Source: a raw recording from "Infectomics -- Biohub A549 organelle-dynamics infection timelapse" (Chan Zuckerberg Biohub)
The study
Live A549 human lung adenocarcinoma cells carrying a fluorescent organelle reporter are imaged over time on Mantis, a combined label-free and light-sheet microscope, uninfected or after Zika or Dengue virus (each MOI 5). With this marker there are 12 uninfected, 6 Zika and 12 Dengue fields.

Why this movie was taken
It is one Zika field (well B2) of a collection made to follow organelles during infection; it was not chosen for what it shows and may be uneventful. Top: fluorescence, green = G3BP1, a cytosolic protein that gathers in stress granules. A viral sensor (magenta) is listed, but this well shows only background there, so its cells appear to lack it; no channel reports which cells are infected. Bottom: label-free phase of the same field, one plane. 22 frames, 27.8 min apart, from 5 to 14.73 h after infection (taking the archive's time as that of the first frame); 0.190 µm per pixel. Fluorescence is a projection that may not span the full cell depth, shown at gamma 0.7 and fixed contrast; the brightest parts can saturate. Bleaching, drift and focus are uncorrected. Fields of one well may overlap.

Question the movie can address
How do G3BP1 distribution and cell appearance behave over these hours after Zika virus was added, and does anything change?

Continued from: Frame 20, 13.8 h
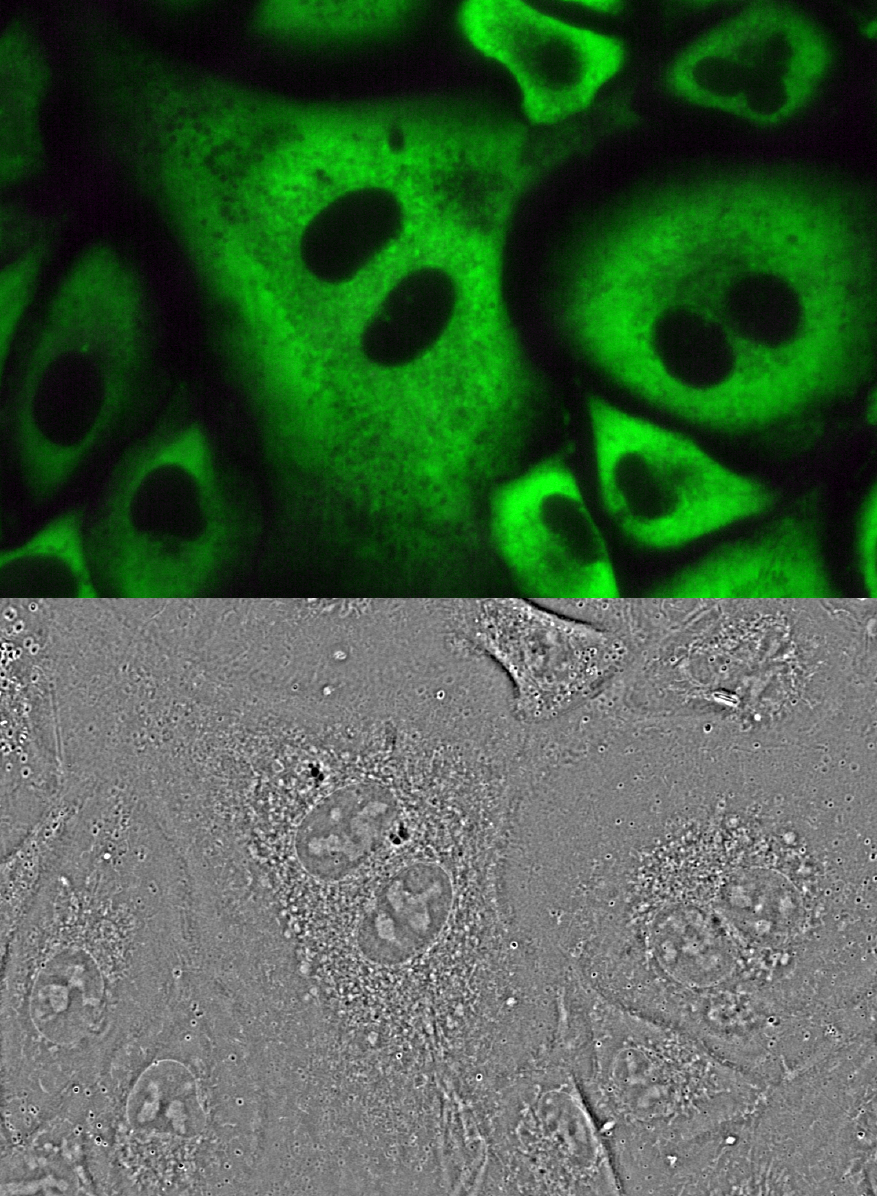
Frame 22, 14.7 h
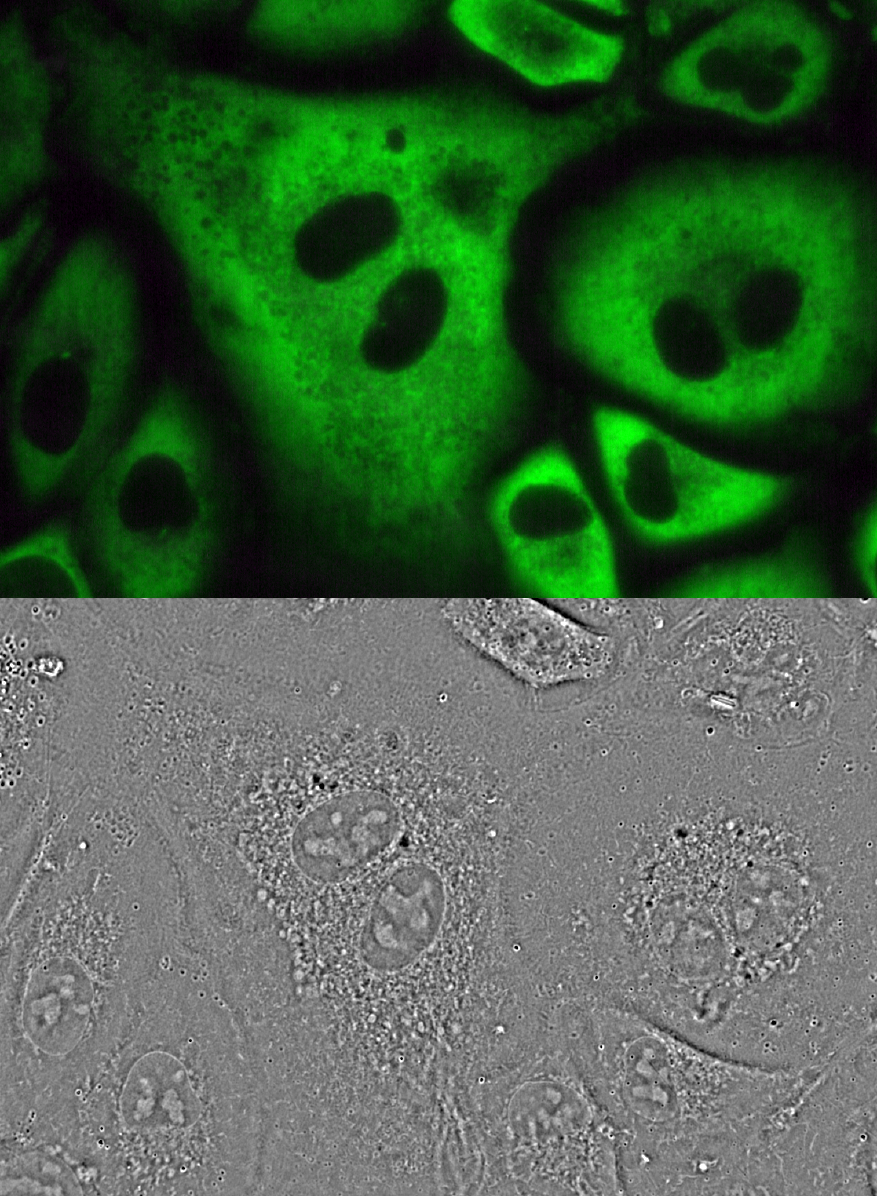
The two daughters are settling into G1-like interphase. Their nuclei enlarge to about 95–100 µm² by 14.7 h, from about 40 µm² at 13.3 h, and exclude G3BP1 more cleanly, and the nucleoli already visible at 13.8 h sharpen, as expected once chromatin decondenses and rRNA transcription resumes. One nucleus swings into a broad oval. The other is two-lobed again at 14.3 h before elongating, with a shallow notch left, so its shape fluctuates; rotation or cytoskeletal pressure probably contributes. The dim zone beside it persists.

The largest binucleate cell extends its upper flank as the cell at the top edge retracts its adjacent corner. The small G3BP1-free spots crowding its opposite upper corner stay numerous and look larger and sharper, probably vesicles or droplets displacing thin cytosol, and the patch beside its upper nucleus darkens again. The round binucleate cell shows a few such spots at 14.3 h, with dark bodies in phase, but most are gone by 14.7 h.

No cell has mounted a detectable stress-granule response by 14.7 h. Without an infection marker, that cannot distinguish viral suppression from absent infection.

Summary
G3BP1 is a cytosolic RNA-binding protein that condenses with untranslated mRNA into stress granules when translation initiation stalls. From 5.0 to 14.7 h after Zika was added, these A549 cells kept it dispersed in the cytoplasm and excluded from interphase nuclei. Their other activities continued. Edges advanced and retracted, nuclei turned and deformed reversibly, and the largest binucleate cell spread into space left by a neighbour (from about 7.8 h). A cell at the top edge blebbed from about 5.9 to 7.3 h, and more weakly later, but survived.

The bright single-nucleus cell entered mitosis by 12.4 h, when G3BP1 entered its nuclear region, and reached probable late anaphase at 12.9 h. By 13.3 h its daughters had separated and were respreading. Their nuclei excluded G3BP1 again, and nucleoli were visible by 13.8 h. A neighbour partly out of view probably divided near 9.2 h. Meanwhile the largest binucleate cell gained small G3BP1-free spots, probably organelles or droplets displacing cytosol. No cell visibly collapsed or died.

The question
The movie answers this partly. No stress-granule response could be seen at any sampled time: G3BP1 is diffuse at 5.0, 7.8, 10.1, 12.9 and 14.7 h, and the few juxtanuclear puncta neither multiply nor spread. Granules that formed and dissolved within 27.8 min, were very small, or lay outside the projection, could be missed.

Appearance did change, through motility, one clear division (12.4–13.3 h) and more G3BP1-free spots (from about 10.6 h, numerous by 12.4 h), but none of this can be assigned to Zika. Uninfected fields from another well also keep G3BP1 dispersed and contain dividing and binucleate cells, lobed nuclei and phase-dark bodies with G3BP1-free spots. In other work, only about 10% of Zika-infected Huh7 cells had stress granules at 24 h, and the virus blocked those induced by arsenite (PMC6613768), so their absence does not mean absence of infection. Without an infection marker or a stress challenge, the movie cannot distinguish viral suppression, untriggered stress signalling and absent infection.

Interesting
1. Several cells keep one or a few G3BP1 puncta beside the nucleus, often in a nuclear hollow. A cell at the left edge keeps its punctum from 5.0 to 14.7 h; those of the dividing cell were no longer evident by 12.9 h. They could lie at the centrosome, Golgi or lysosomes. Persistence is fairly certain, identity is not. Staining for pericentrin, GM130, LAMP1 and a second granule protein would test this.

2. G3BP1-free spots accumulate in the largest binucleate cell's upper corner, and a larger round void above its upper nucleus persists from 8.2 to 14.7 h, with a matching dark body in phase by 9.6 h. These could be droplets, endosomes or vacuoles; similar bodies in uninfected cells make a viral cause only a guess. Lipid and endolysosomal dyes, and NS3 or double-stranded RNA staining, would help.

3. Some cells are binucleate or have strongly lobed nuclei, as uninfected ones do. One lobed nucleus at lower left loses most of its lobes but keeps a shallow notch at 14.7 h, while another near the top stays lobed and rearranges. Mechanical or cytoskeletal causes are plausible. Lamin and tubulin imaging, with drug perturbation, would test them.

